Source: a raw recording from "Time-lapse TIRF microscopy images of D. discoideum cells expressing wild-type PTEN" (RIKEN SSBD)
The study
PTEN is a PI(3,4,5)P3 phosphatase that shuttles between cytoplasm and plasma membrane. The authors image single PTEN molecules in living, starved Dictyostelium cells, comparing wild type with mutants PTEN1 to PTEN7, in which progressively more positive charge is removed from the c-alpha-2 helix of the C2 domain.

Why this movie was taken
It is the single field for PTEN7 in that comparison; the exact substitutions are not given. PTEN7 is HaloTag-fused and labelled with tetramethylrhodamine (grey). TIRF shows the glass-facing membrane; small spots within a cell are labelled molecules at the membrane, and a spot can vanish by unbinding, blinking or bleaching. Spots outside cells are probably dye or debris. Cells were starved for 4 h (cAMP pulses in the last 3 h) and lie under agarose; no stimulus or drug during imaging is recorded. 223 consecutive frames, 33 ms apart, 2.57 to 9.97 s; earlier frames are omitted because of a fading glow, of which a trace may remain. Listed scale 0.033 µm per pixel, perhaps twofold too small. Smoothed, frame median subtracted, no bleaching correction; contrast is set per movie. The bright top band and dark left margin are probably artefacts.

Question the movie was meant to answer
Where, how often and for how long do PTEN7 molecules appear at the glass-facing membrane, and do they move?

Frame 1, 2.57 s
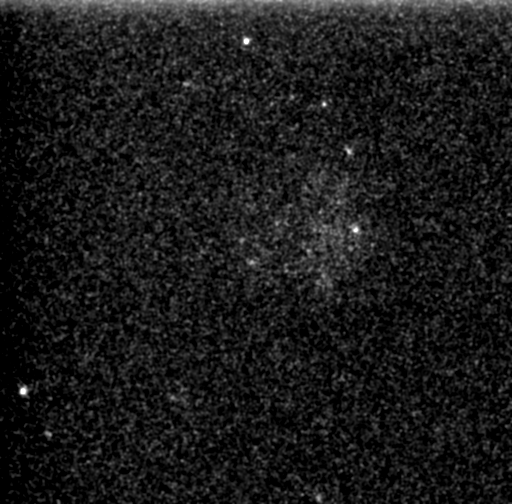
PTEN is the lipid phosphatase that strips the 3-phosphate from PI(3,4,5)P3, and in a starved, cAMP-responsive Dictyostelium cell it shuttles between the cytoplasm and the inner face of the plasma membrane. Other work shows that it binds only briefly, helped by basic residues that contact acidic lipids, and that in migrating cells it is depleted at the front, which lets PI(3,4,5)P3 build up there and favour actin assembly. PTEN7 has lost the most positive charge from the C2-domain cα2 helix in this series, so the movie asks how well the protein still docks once that electrostatic grip is weakened: how often, for how long, and whether it slides while bound.

At this moment very little PTEN7 is resolved at the membrane. A faint, uneven haze probably marks the cell, with PTEN7 moving too fast to resolve or lying just above the membrane, though residual fading glow could contribute. One compact spot at the edge of the haze and a few dim ones within it are candidate bound molecules. The sharp spots far from the haze are more likely dye or debris on the glass. Sparse binding would suit a weakened helix, but labelling density and expression are unknown, and one frame gives neither dwell time nor motion.

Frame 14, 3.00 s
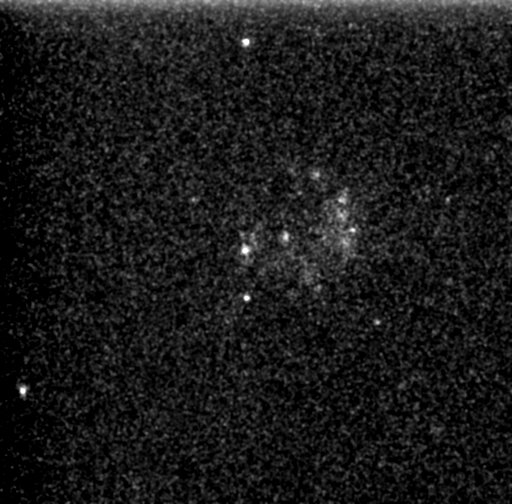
PTEN7 still reaches the glass-facing membrane, mostly in brief visits. Over 0.43 s, compact spots light up at different sites across the cell's footprint, and several are gone by the next view, about 0.07–0.1 s later. The bright molecule at the side opposite the denser haze is faint at 2.87 s, bright from 2.90 s and still there at 3.00 s, having shifted by about 0.2 µm between 2.94 and 2.97 s (perhaps twice that, given the uncertain scale), as a weakly held molecule might. Such short visits fit a C2 helix with a weakened grip on acidic lipids, but blinking, bleaching or escape from the TIRF layer could end them too. Similar short-lived spots also appear outside the cell, so some inside may be free dye.

The haze keeps to one area while its texture is constantly reshuffled, which favours mobile PTEN7 in or near the membrane over residual glow. The spot at the haze's edge lasts throughout and creeps only about 0.08 µm, yet spots on the glass do not move at all over the same time. It may be an unusually stable molecule or something carried by the cell, rather than dye fixed to the glass.

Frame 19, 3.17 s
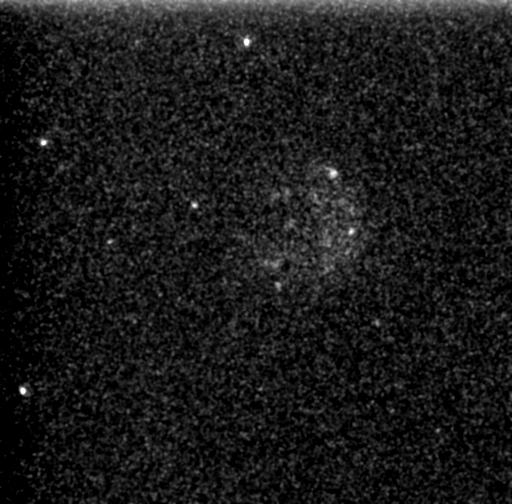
PTEN7 keeps exchanging at the membrane, and one visit can now be followed to its end. The bright molecule opposite the denser haze, bright since 2.90 s, is still bright at 3.04 s, shifts slightly and looks elongated, then leaves only a dim patch at 3.07 s. That gives roughly 0.17 s of bright signal, ended by unbinding, bleaching or blinking. A new spot brightens at the haze's rim at 3.17 s with a short curved smear beside it, possibly a molecule diffusing while bound, although two neighbouring molecules would look similar.

Between these visits the cell holds mainly diffuse signal, in shifting patches and partial arcs around a dimmer area, consistent with many weakly held, fast-moving PTEN7 molecules. The reshuffling is too rapid to call any arc a stable PTEN domain. The persistent edge spot has now crept about 0.14 µm inward since 2.57 s while spots on the glass have stayed still, which argues against dye fixed to the glass. Brief, sharp flashes outside the cell still caution against counting every flash inside as PTEN7.

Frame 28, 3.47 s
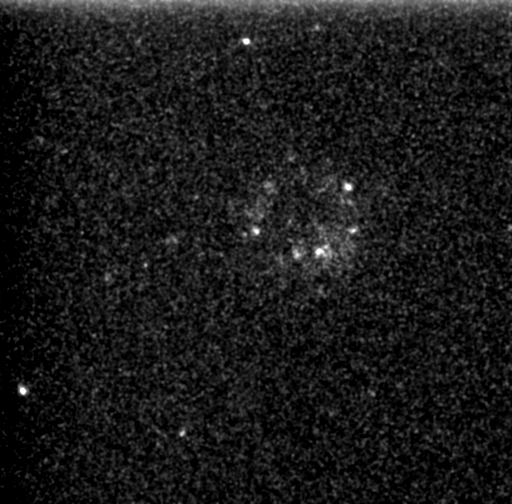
PTEN7 shows up at the membrane in an irregular run of brief bindings. The rim molecule and its curved smear from 3.17 s are gone by 3.24 s, and few compact spots remain until several appear at 3.37 s. The longest new visit is on the side opposite the denser haze: a spot is in place at 3.37 s and still there, dimmer, at 3.47 s, so it lasted at least 0.1 s with almost no drift. By contrast, a diffuse patch in the denser region at 3.44 s is replaced at 3.47 s by compact spots, perhaps mobile PTEN7 slowing down, or simply new arrivals.

At 3.47 s the spots surround a dimmer centre, possibly reflecting uneven contact with the glass, but one frame cannot establish a pattern. The higher count could be chance, since it dips at 3.44 s. A spot well outside the cell stays put from 3.30 to 3.44 s, so a 0.1 s stationary signal alone does not identify PTEN7.

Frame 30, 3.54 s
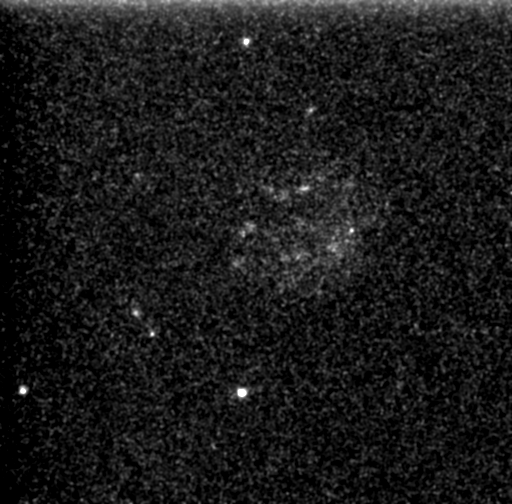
PTEN7 loses most of its resolved membrane foothold here, going from about five compact spots to a mostly diffuse signal in under 0.07 s. The two spots in the denser region at 3.47 s have already become haze by 3.50 s. That weakens my suggestion that mobile PTEN7 was slowing there: any capture was too brief to separate from chance crowding. The visit opposite the denser haze is still bright at 3.50 s but gone at 3.54 s, when only a dim, broken patch lies some 0.4 µm away. If it is the molecule seen since 3.37 s, it stayed about 0.17 s. A bright molecule at the cell's edge, nearly stationary through 3.50 s, also disappears by unbinding, blinking or bleaching.

A short elongated spot appears at 3.54 s, possibly PTEN7 sliding during the exposure, or two neighbours. The spots around a dimmer centre do not persist, so that pattern was probably chance. The persistent spot left beside the denser haze outlasts all these visits, so whatever it is, it does not share their fast turnover. Outside the cell, a far brighter spot appears at 3.50 s and remains, so sudden arrivals are not unique to PTEN7.

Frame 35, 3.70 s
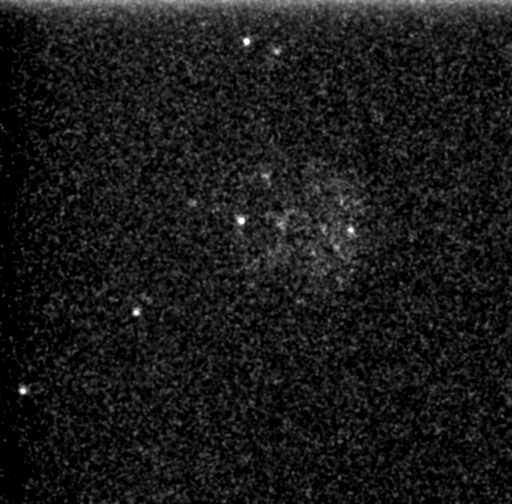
PTEN7 regains a resolved foothold opposite the denser haze, near but not at the place where the last visit ended. A faint spot stays where the dim patch was at 3.54 s, while a broader glow forms beside it at 3.60 s and becomes a sharp, bright spot that barely moves from 3.64 to 3.70 s, about 0.1 s so far. The new spot lies roughly 0.5 µm from the last visit's site (perhaps twice that), so it is not that molecule recovering from a blink in place. One loosely bound molecule may have moved and settled, but a separate arrival would look similar. A local preference for binding is only a guess.

Elsewhere, visits remain fleeting: the elongated spot is gone by 3.57 s, so its sliding cannot be tested. A faint spot just beyond the haze at 3.57 s is replaced by one about 0.7 µm further out at 3.60 and 3.64 s. That jump is long for bound PTEN, so two emitters are more likely than one.

Outside the cell, the bright arrival from 3.50 s is lost by 3.60 s. The outside spot seen from 3.30 to 3.44 s goes dark at 3.47 s and is fully bright again in place by 3.60 s, so the dye blinks on the same time scale as the visits inside.

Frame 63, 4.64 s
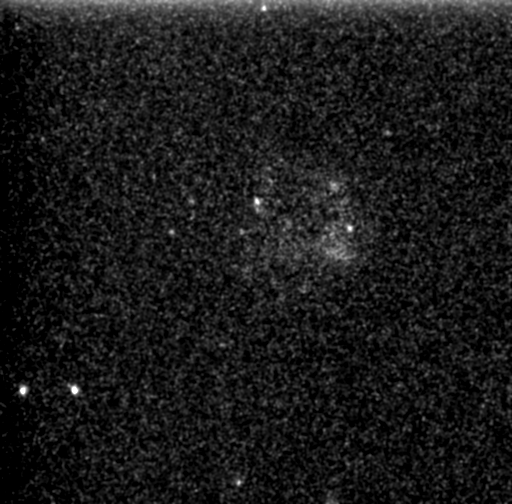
PTEN7 keeps sampling the glass-facing membrane without building up a lasting bound population. The molecule opposite the denser haze at 3.70 s is gone by 3.87 s, ending a visit of under about 0.25 s. From 4.17 to 4.27 s another bright molecule on that side gives good evidence of movement while bound: in four consecutive exposures it travels about 0.45 µm along the rim in shrinking steps (perhaps twice that, given the uncertain scale), and only a faint spot is left at 4.30 s. Steps of up to 0.3 µm per exposure suit weakly held PTEN, which in other work diffuses at about 0.4–0.75 µm²/s [PMC6203803]. At 4.47 s, seven or so soft spots are scattered across the footprint, and nearly all are gone by 4.64 s. Their blur probably reflects molecules moving while weakly held, and the tailed spot at 4.64 s may be another, though two neighbours could also produce it.

The haze remains in the same region while its dense patches rearrange, so fast exchange continues without a stable PTEN domain.

The persistent spot beside the haze, dimmer at 4.00 s, and one far outside the cell are present at every view. In fixed cells the same dye bleached at only about 0.1 per second [PMC3542079], so bleaching alone is unlikely to explain the short visits, favouring unbinding, although blinking remains possible.

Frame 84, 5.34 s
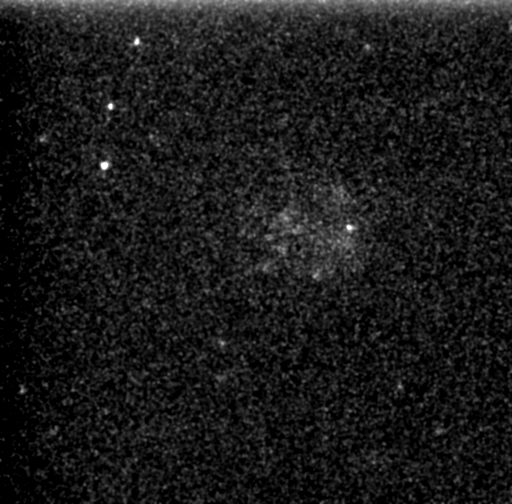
PTEN7 or a look-alike now gives the longest clear visit opposite the denser haze. The tailed spot at 4.64 s becomes rounder and much brighter by 4.67 s and stays at one place through 4.94 s, then is gone by 4.97 s, so if it is one emitter it stayed about 0.33 s. That weakens my suggestion that it was sliding. Its peak outshines the other visits and resembles the bright spots outside the cell, so stuck dye remains a serious alternative to an unusually stable PTEN7 molecule.

Afterwards the same side holds only soft, changing clusters, and by 5.34 s the haze also fills the centre. Weakly bound, mobile PTEN7 would explain this; a changing gap between membrane and glass could add to it.

The long-lived spot outside the cell is almost lost by 5.34 s, so such dyes do go dark, though more slowly than most visits end. The spot beside the haze dims at 5.24 s, then recovers.

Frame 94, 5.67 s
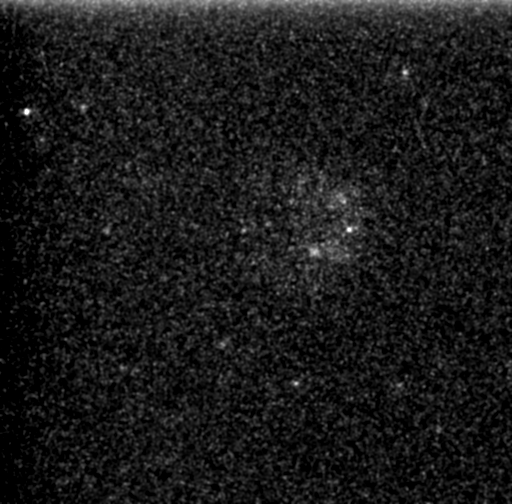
PTEN7 again appears to move while bound, this time within the haze. A bright, slightly blurred spot, absent at 5.34 s, is there at 5.37 s and can be followed in consecutive exposures through 5.47 s. It shifts by about 0.2 µm from 5.40 to 5.44 s and by nearly 0.3 µm overall (perhaps twice that, given the uncertain scale). Neither the persistent spot beside the haze nor the spots on the glass follow, which rules out stage drift. A weakly held protein diffusing along the inner leaflet would produce this, though so short a path gives no diffusion rate and a second molecule could have replaced the first. The spot is gone by 5.50 s, so the visit lasted about 0.13 s.

Little but smooth haze remains then, so PTEN7 was probably moving too fast to resolve. By 5.67 s soft spots return on the denser side while the centre dims again, so the filling at 5.34 s was transient.

Outside the cell, the long-lived spot that had almost gone dark at 5.34 s is bright again in place at 5.47–5.50 s before it is lost, and another stays put from 5.57 to 5.67 s. Displacement therefore separates PTEN7 from stuck dye better than duration does.

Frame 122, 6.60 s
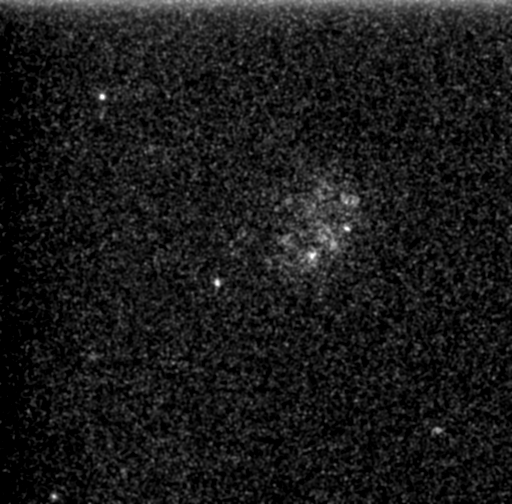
PTEN7 keeps turning over at the membrane, with most resolved visits still brief. Compact spots in the haze at 6.14 s are absent at 5.97 s and no longer in place at 6.30 s, so each lasted less than about 0.33 s. The haze shifts from grainy arcs around a dim centre at 5.84 s, to nearly smooth at 6.44 s, to its densest at 6.60 s, with a bright spot near its lower rim. More PTEN7 may be loosely held there, or the membrane may have moved nearer the glass; one view cannot show a lasting rise.

A spot that appears by 5.84 s near the footprint's margin, away from the haze, is lost at 6.30 s and returns in place at 6.44 and 6.60 s. A stuck, blinking dye would explain this best, so blinking deserves more weight against unbinding than I gave it. At 5.97 s the spot beside the haze is briefly larger and brighter, probably from a close neighbour, a reminder that overlapping molecules can mimic movement.

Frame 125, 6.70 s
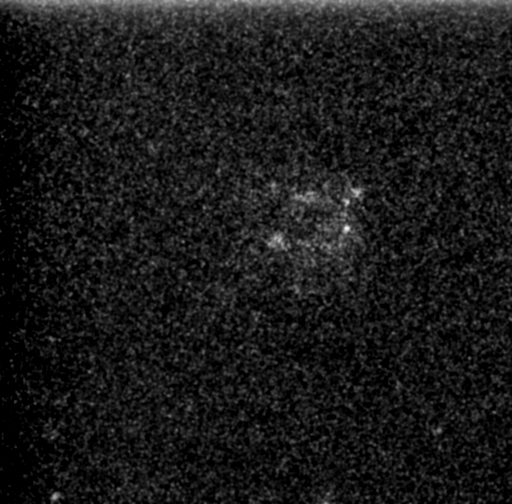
PTEN7's apparent build-up at 6.60 s does not last. The haze thins over the next 0.1 s, so a loosely held pool quickly turning over fits better than lasting recruitment, though membrane height could still contribute. The bright spot near the lower rim becomes softer and lobed at 6.64 s and is lost into haze by 6.67 s, as expected if PTEN7 moved faster or unbound.

On the opposite side of the haze, a soft patch at 6.64 s gives way to a sharp, tailed spot at 6.67 s and to a broad smear there at 6.70 s. One PTEN7 molecule may have paused for about one exposure between mobile phases, but a separate, very brief binding within the haze would look the same.

The spot at the footprint's margin is bright through 6.67 s and gone by 6.70 s. Such an abrupt loss without movement fits a single stuck dye blinking or bleaching, whereas the spots in the haze blur and spread. The spot beside the haze stays in place.

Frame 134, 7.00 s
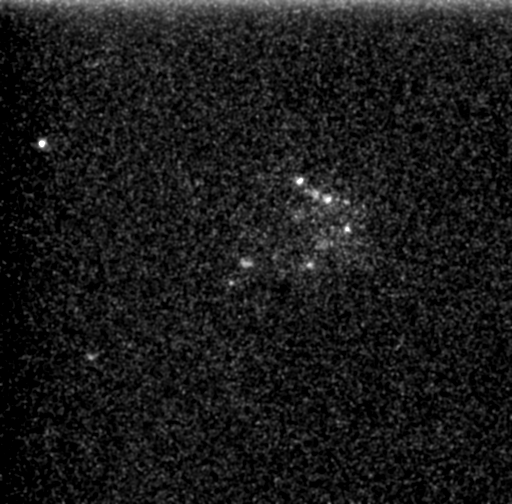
PTEN7 goes from mostly mobile to mostly resolved binding in about 0.03 s: the clustered arc of haze at 6.97 s gives way at 7.00 s to several compact spots, some along its upper rim and others on the lower and opposite sides. Some molecules may have slowed or bound while others arrived, but their identities cannot be traced. Similar bursts at 3.47 and 4.47 s did not last, so chance is enough to explain this one.

One spot at the lower rim is sharp from 6.94 s and still in place at 7.00 s, about 0.1 s with little drift, so PTEN7 may sometimes bind without visibly sliding. A bright upper-rim spot at 6.77 s fades at 6.80 s, is lost by 6.84 s, and another appears almost there at 7.00 s: rebinding or a blinking dye. A bright, stationary molecule beside the persistent spot lasts from 6.84 to 6.94 s, four exposures, and is nearly lost by 6.97 s. Bright stationary spots outside the cell keep its origin uncertain too.

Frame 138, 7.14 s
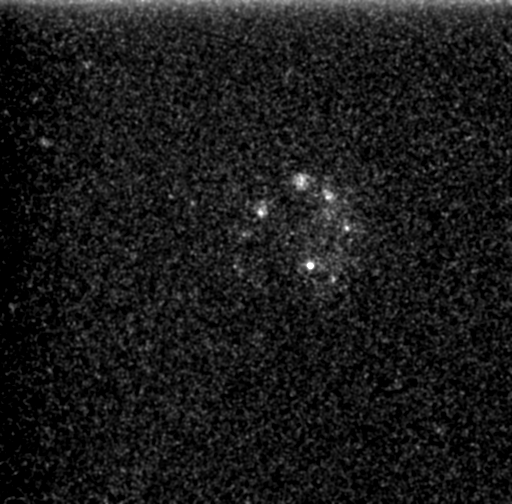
PTEN7 may be moving while bound on the side opposite the denser haze, though only a short stretch is convincing. A compact spot with a smear beside it at 7.07 s is replaced at 7.10 s by a fuzzy patch some 0.8 µm away, a jump too long for known PTEN diffusion in 0.03 s and more like a separate arrival. From there a sharp, tailed spot lies about 0.2 µm further on at 7.14 s, as one weakly held molecule blurred by diffusion and then slowing would look. The upper-rim signal also shifts, smears and ends as a broad cluster, probably mobile molecules overlapping.

The lower-rim spot has now stayed put since 6.94 s, about 0.2 s, and brightens sharply in place at 7.10 s. That weakens my reading of it as PTEN7 bound without sliding: stuck dye, or a second emitter arriving there, is just as likely. The molecule beside the persistent spot returns in place at 7.07 and 7.10 s after about 0.1 s of near-darkness, by blinking or rebinding.

At 7.07–7.14 s the signal surrounds a dimmer centre, but the opposite side is almost as dim except at its few spots. Closer membrane–glass contact along the denser rim could produce this without a PTEN-specific domain.

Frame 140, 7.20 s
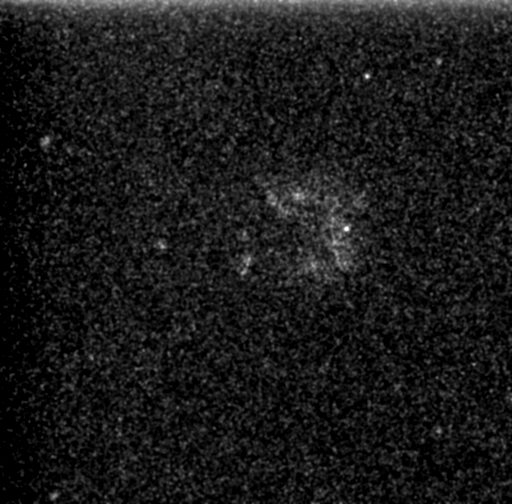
PTEN7 slips back from resolved binding into fast, unresolved motion, in about 0.07 s. The molecule opposite the denser haze is still compact at 7.17 s, having shifted again by about 0.25 µm from 7.14 s (up to twice that), but by 7.20 s only streaky haze remains nearby. This modestly strengthens the case for one molecule moving while bound since about 7.10 s, then speeding up or unbinding. The upper-rim cluster likewise fades and shifts inward, and its neighbour is lost into haze by 7.17 s, as mobile, weakly held molecules would be.

The lower-rim spot dims in place at 7.17 s and is gone at 7.20 s, after roughly 0.27 s. Its rise and stepwise loss suit two overlapping emitters, one of them transient, but cannot tell bound PTEN7 from stuck dye. The persistent spot brightens without moving as the others disappear, so a general loss of focus or illumination is unlikely. A short streak on the opposite side at 7.20 s is perhaps another diffusing molecule.

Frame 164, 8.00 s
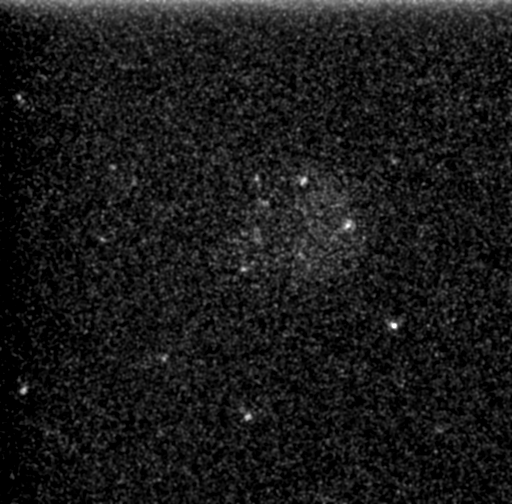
PTEN7 keeps cycling between brief, resolved binding and fast, diffuse motion, with no lasting build-up at the membrane. At 7.34 s one sharp molecule in the lower haze and a softer one on the opposite side stand out. The first holds its place from 7.30 to 7.37 s, about 0.1 s; the second lies about 0.4 µm from a bright spot at 7.30 s (perhaps twice that) and is lost by 7.37 s, so it may have moved while bound or replaced that spot. Either visit could end by unbinding, blinking or bleaching. The spot with streaks in the upper haze at 7.60 s is similarly transient; it may be a mobile molecule pausing, or several overlapping.

The haze condenses into changing patches through 7.87 s, then becomes smoother at 8.00 s as compact spots appear at its upper rim and on the opposite side. Several new spots outside the cell at that moment mean some of these could be dye.

Soft spots lie within the centre at 7.74 s and no clear ring remains at 8.00 s, so the arrangement around a dimmer centre does not last. A stationary spot outside stays bright from 7.30 to 7.80 s, outlasting the visits inside.

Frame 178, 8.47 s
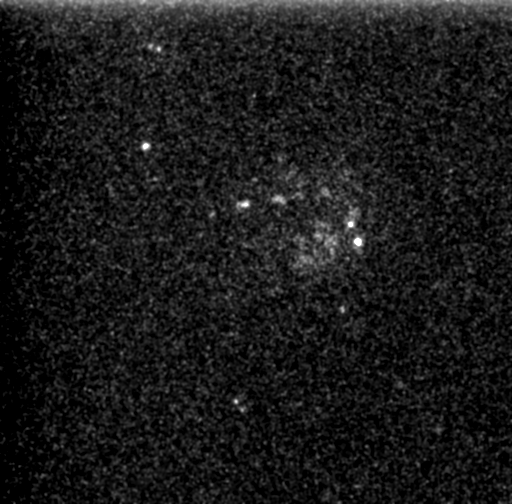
PTEN7 makes a run of bindings at the haze's upper rim rather than one continuous track. Compact spots lie there at 8.00, 8.07 and 8.17 s, each about 0.2 µm further outward (up to double that, given the uncertain scale), but none is resolved on that path at 8.04, 8.10 or 8.14 s. Successive arrivals therefore fit at least as well as one weakly held molecule that moves too fast to resolve and then pauses. The last spot stays put through 8.20 s, is faint at 8.24 s and is lost by 8.30 s.

Other visits clearly hold their place. One, inward and toward the opposite side, appears at 8.30 s, is sharpest at 8.40 s, dims at 8.44 s and is a soft smear at 8.47 s, lasting at least about 0.17 s. Another, between it and the persistent spot, stays at one point from 8.27 to 8.37 s, dims at 8.40 s and is back in place at 8.44 s. A blink or quick rebinding would explain that return; blinking would mean that a visit can outlast the bright periods that make it up.

The very bright newcomer beside the persistent spot at 8.47 s could be dye, as a similarly bright spot appears outside the cell.

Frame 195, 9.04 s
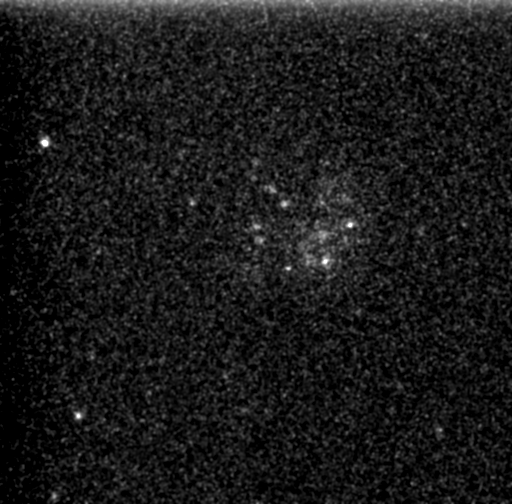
PTEN7, or a blinking dye, now keeps reappearing at nearly one site on the side opposite the denser haze, while other visits stay brief. The soft smear there at 8.47 s is sharp from 8.50 to 8.57 s and dim at 8.67 s, so this visit lasted at least 0.2 s, or nearly 0.4 s if it is the molecule followed from 8.30 s. It is lost by 8.77 s, when mainly hazy arcs of mobile PTEN7 remain. A spot is back there at 8.84 s, and at 8.87 s two molecules are resolved side by side, about 0.25 µm apart. The spot a few tenths of a micrometre away at 8.94 s, and nearly back at 9.04 s, may therefore be the second molecule rather than the first moving; local rebinding fits better than before, but blinking and chance arrivals remain possible.

A second such site lies between the lower haze and the persistent spot: a spot first seen at 8.27 s is still there in most exposures through 8.74 s and again at 8.84–8.87 s, always within about 0.1–0.15 µm. Its dim gaps suit a blinking molecule, or rebinding at one spot of membrane.

The bright newcomer beside the persistent spot is gone by 8.50 s. By 9.04 s, several compact spots are back, including a bright one in the lower haze, but their dwell times are not yet known.

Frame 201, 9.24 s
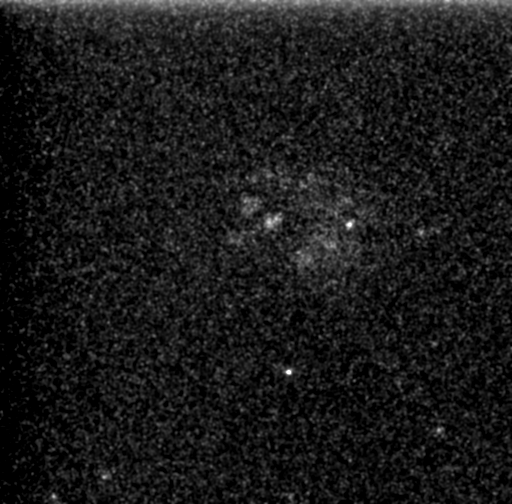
PTEN7 briefly collapses into mobile signal, then binds again on the side opposite the denser haze. One compact molecule there holds its place from 9.04 to 9.10 s and is only a faint patch by 9.14 s. A soft, two-lobed patch follows a little further toward the lower haze at 9.17 s, sharpens into a bright spot with a smear at 9.20 s, then broadens almost in place at 9.24 s. One weakly held molecule may have paused for about one exposure between mobile phases, as suspected at 6.67 s, but overlapping molecules or stuck dye would look similar.

The bright lower-haze molecule brightens at 9.07 s, dims in place and is gone by 9.14 s, another brief visit without sliding. Beside it, a soft patch recurs at nearly one site through 9.24 s, hinting at local rebinding or closer membrane contact. Outside the cell, a spot appears at 9.14 s and is lost by 9.20 s, so brevity alone does not identify PTEN7.

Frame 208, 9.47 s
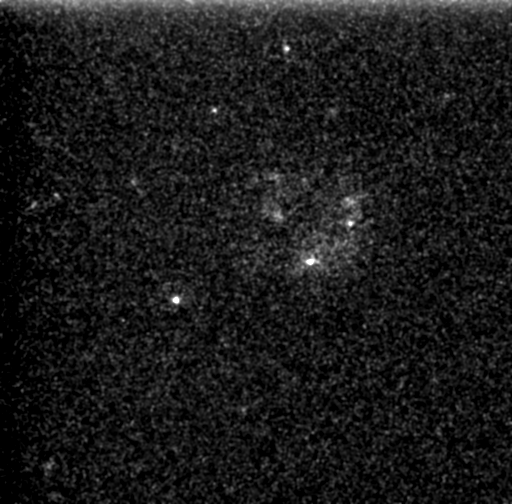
PTEN7 keeps returning to the area opposite the denser haze, though not to one exact point. The two-lobed patch there at 9.24 s is gone at 9.27 s, replaced by a sharp spot almost in place at 9.30 s. Softer single or paired spots follow through 9.47 s, most within about 0.7 µm and the farthest about 0.9 µm away (perhaps twice that). Rebinding in a small area, one molecule alternately moving and pausing, several overlapping molecules or separate chance arrivals would fit. The changing position and shape argue against a single stuck, blinking dye.

In the lower haze, the soft patch also recurs at its site, strengthening that earlier hint, until a bright, compact, slightly elongated spot appears there at 9.47 s. Loosely held PTEN7 may have slowed, but a new arrival or stuck dye is equally plausible, since a similarly bright spot appears outside the cell at 9.44 s and stays. Between the spots the centre is about as dim as the opposite side, and only the denser side keeps a strong haze, still compatible with uneven membrane–glass contact.

